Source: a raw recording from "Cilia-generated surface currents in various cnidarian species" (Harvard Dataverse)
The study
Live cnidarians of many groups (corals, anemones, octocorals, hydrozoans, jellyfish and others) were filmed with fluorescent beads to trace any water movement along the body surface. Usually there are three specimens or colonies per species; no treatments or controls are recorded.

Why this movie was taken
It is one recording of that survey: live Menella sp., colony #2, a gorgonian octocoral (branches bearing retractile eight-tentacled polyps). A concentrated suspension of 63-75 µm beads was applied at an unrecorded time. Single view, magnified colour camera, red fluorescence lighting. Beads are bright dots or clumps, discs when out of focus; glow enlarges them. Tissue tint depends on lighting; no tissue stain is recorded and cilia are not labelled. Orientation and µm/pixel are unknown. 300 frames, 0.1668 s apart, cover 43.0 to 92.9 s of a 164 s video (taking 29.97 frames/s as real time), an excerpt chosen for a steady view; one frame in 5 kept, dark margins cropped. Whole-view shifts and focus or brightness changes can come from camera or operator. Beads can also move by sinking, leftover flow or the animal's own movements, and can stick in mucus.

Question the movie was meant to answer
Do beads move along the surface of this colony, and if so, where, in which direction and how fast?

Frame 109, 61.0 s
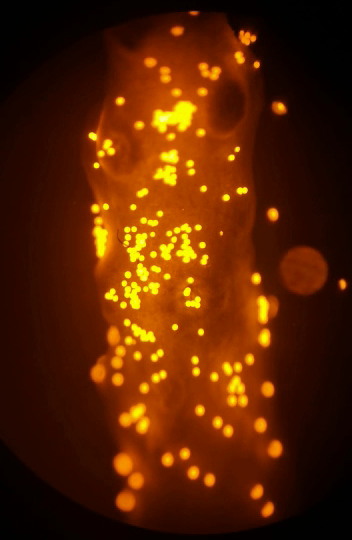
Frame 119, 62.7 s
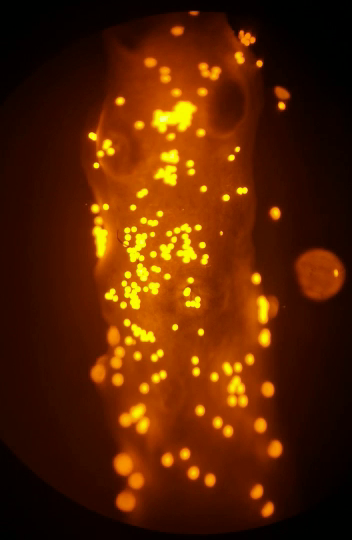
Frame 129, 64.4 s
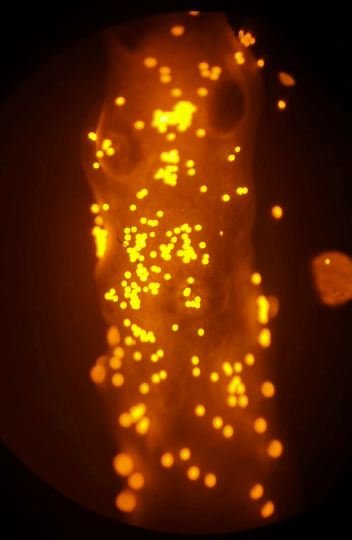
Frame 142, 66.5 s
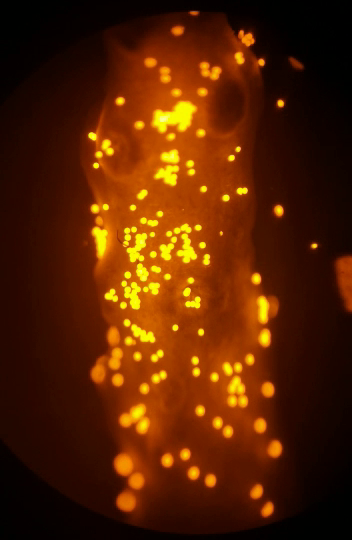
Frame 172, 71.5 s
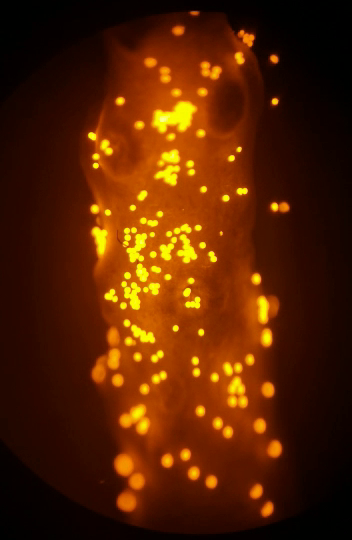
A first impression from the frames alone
A bound bead pair turns and glides over bare rind along a bent path, starting earlier than the notes say. Frames: the close-ups show the pair already shifting and changing orientation by about 62.7-65.7 s, before the 66.5 s start in the notes. It gathers speed, glides at a nearly even pace to about 80 s, then bends away from the recess end and stops between 88.6 and 92.9 s, still joined. The adjacent single bead and clusters stay nearly still. Inference: gradual release, a steady glide and a late bend could mean a mucus raft crossing patches of differing ciliary drive or adhesion. Sliding down a curved flank into a hollow fits as well.

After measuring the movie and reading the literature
Two stuck beads slip across a sea fan
On a sea-fan coral whose genus is reported to make no surface currents, one joined pair of beads swung round, slid about a third of a millimetre over bare skin and stopped while its nearest neighbours barely moved, most likely because it slipped loose, though what pushed it was not tested.

Menella is a gorgonian whose branches are covered by living rind. One joined pair of beads seemed to be carried over that rind, perhaps as a mucus raft crossing patches of cilia. No inverted branch, height map, mucus label or dead-tissue control exists, so the cause cannot be settled here.

The motion is real but single: 1 of 116 tracked on-branch beads moved more than 20 px. After subtracting two nearby beads, the pair hardly shifts until 61 s, although it is already turning. It passes 0.5 px at 62.0 s and 2 px at 65.9 s, so the reader was right about the early start. It glides at 1.1-1.6 px/s, nearly stalls at 80 s, speeds up again while bending down the image, and is almost still from 90 s. Net displacement is 23.7 px, the axis turns 91 degrees, and the beads stay joined. The three nearest tracked spots move 0.5-2.6 px. Frames show no repeats or jumps, and drift is under 1.5 px. With bead spacing as an inferred scale, the pair went about 0.3 mm at up to 20 um/s.

The ciliary reading is not supported. Of 22 beads moving more than 4 px, 14 went outward and 8 inward, p=0.29, and the others did not speed up with the pair. Late in the movie a faint wisp at its old place stayed put; earlier matching was unreliable. The source paper lists Menella as lacking surface currents and found no surface cilia in six other octocorals, but Menella was not stained.

Passive slip is the simplest account: a weakly held pair pivots free, slides and sticks again. That matches the reader's adhesion and gradual-release options. The beads were slightly dense but nearly buoyant, in still, shallow water. Calculated free sinking is up to about 168 um/s, so a small weight could suffice. Several measurements do not help: movers show no downhill bias, the pair first moves up the image, focus shows no descent, and free drifters give mixed signs, one with the pair and two against. Which push acted is unknown, and an unseen mucus thread remains the main rival.

Neither of two other colonies shows such a glide over in-focus rind. In colony #3 a blurred clump beside the branch turns and shifts 24 px. What remains new is one measured slip, chiefly a warning that one gliding particle is not a current.

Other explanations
1. Pull or drag through an unseen mucus thread or film, without cilia: about 0.2. For: joined beads, pivot, bends, sudden stop; a faint wisp appears where the pair had sat. Against: templates of the wisp move by no more than 1 px from frames 201 to 300 while the pair goes on. Earlier matches jump by 8-9 px and are unreliable beside the bead halo, so early attachment is not excluded. Mucus is unlabelled.
2. Tissue movement: about 0.04. Two tissue-texture patches shift by no more than 2 px against 24 px for the pair; local shading does change.
3. Patchy ciliary drive of a raft: about 0.04. Against: no common direction in 116 on-branch tracks, neighbours nearly still, and the paper reports no surface currents in Menella and no surface cilia in 6 of 6 octocoral species stained. Menella was not among the 6, so cilia are not directly excluded here.
4. A general gust over the branch: low, not separately scored (part of the main explanation). The other beads did not speed up; a local eddy acting on a loose pair remains possible.
5. Drift or tracking artefact: under 0.01.

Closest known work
PMC13111671 (opened, parts read) is nearest: same deposit and genus, no surface currents in Menella. What is left as new is only one measured slip of one bead pair, with no tested cause.
PMC13319206 (opened, passages read): black corals with beating surface cilia and average near-surface flow of 271-341 um/s. Differs: a coherent flow, over ten times faster, in a hexacoral.
PMC9473484 (not opened, abstract only): sponges move particle-trapping mucus; different animal, and a clearing mechanism.
PMC4740404 (not opened, abstract only): Lophelia mucus imaged by holography, a method that could test the mucus rival.

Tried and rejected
- Common direction among on-branch beads: none. The same tracking found the known pair and the free drifters, so it detects motion.
- Coupling to water flow: mixed, with opposite signs in three drifters whose positions also change. Not used as support.
- Wisp as a tether: stays put late, unreliable early.
- Blur as depth: no descent shown or excluded.
- Orange fleck as a fixed mark: the fit lost it, so beads B and C were used.
- A sinking-speed script failed on syntax and was repeated.
- Two searches on octocoral mucus or sediment shedding returned no bead-slip report.
- Changed after rechecking: novelty from 'artefact', because the motion is real and its cause untested; interpretation to partly supported, because the reader also offered adhesion and sliding; a blurred turning clump in colony #3 was added.

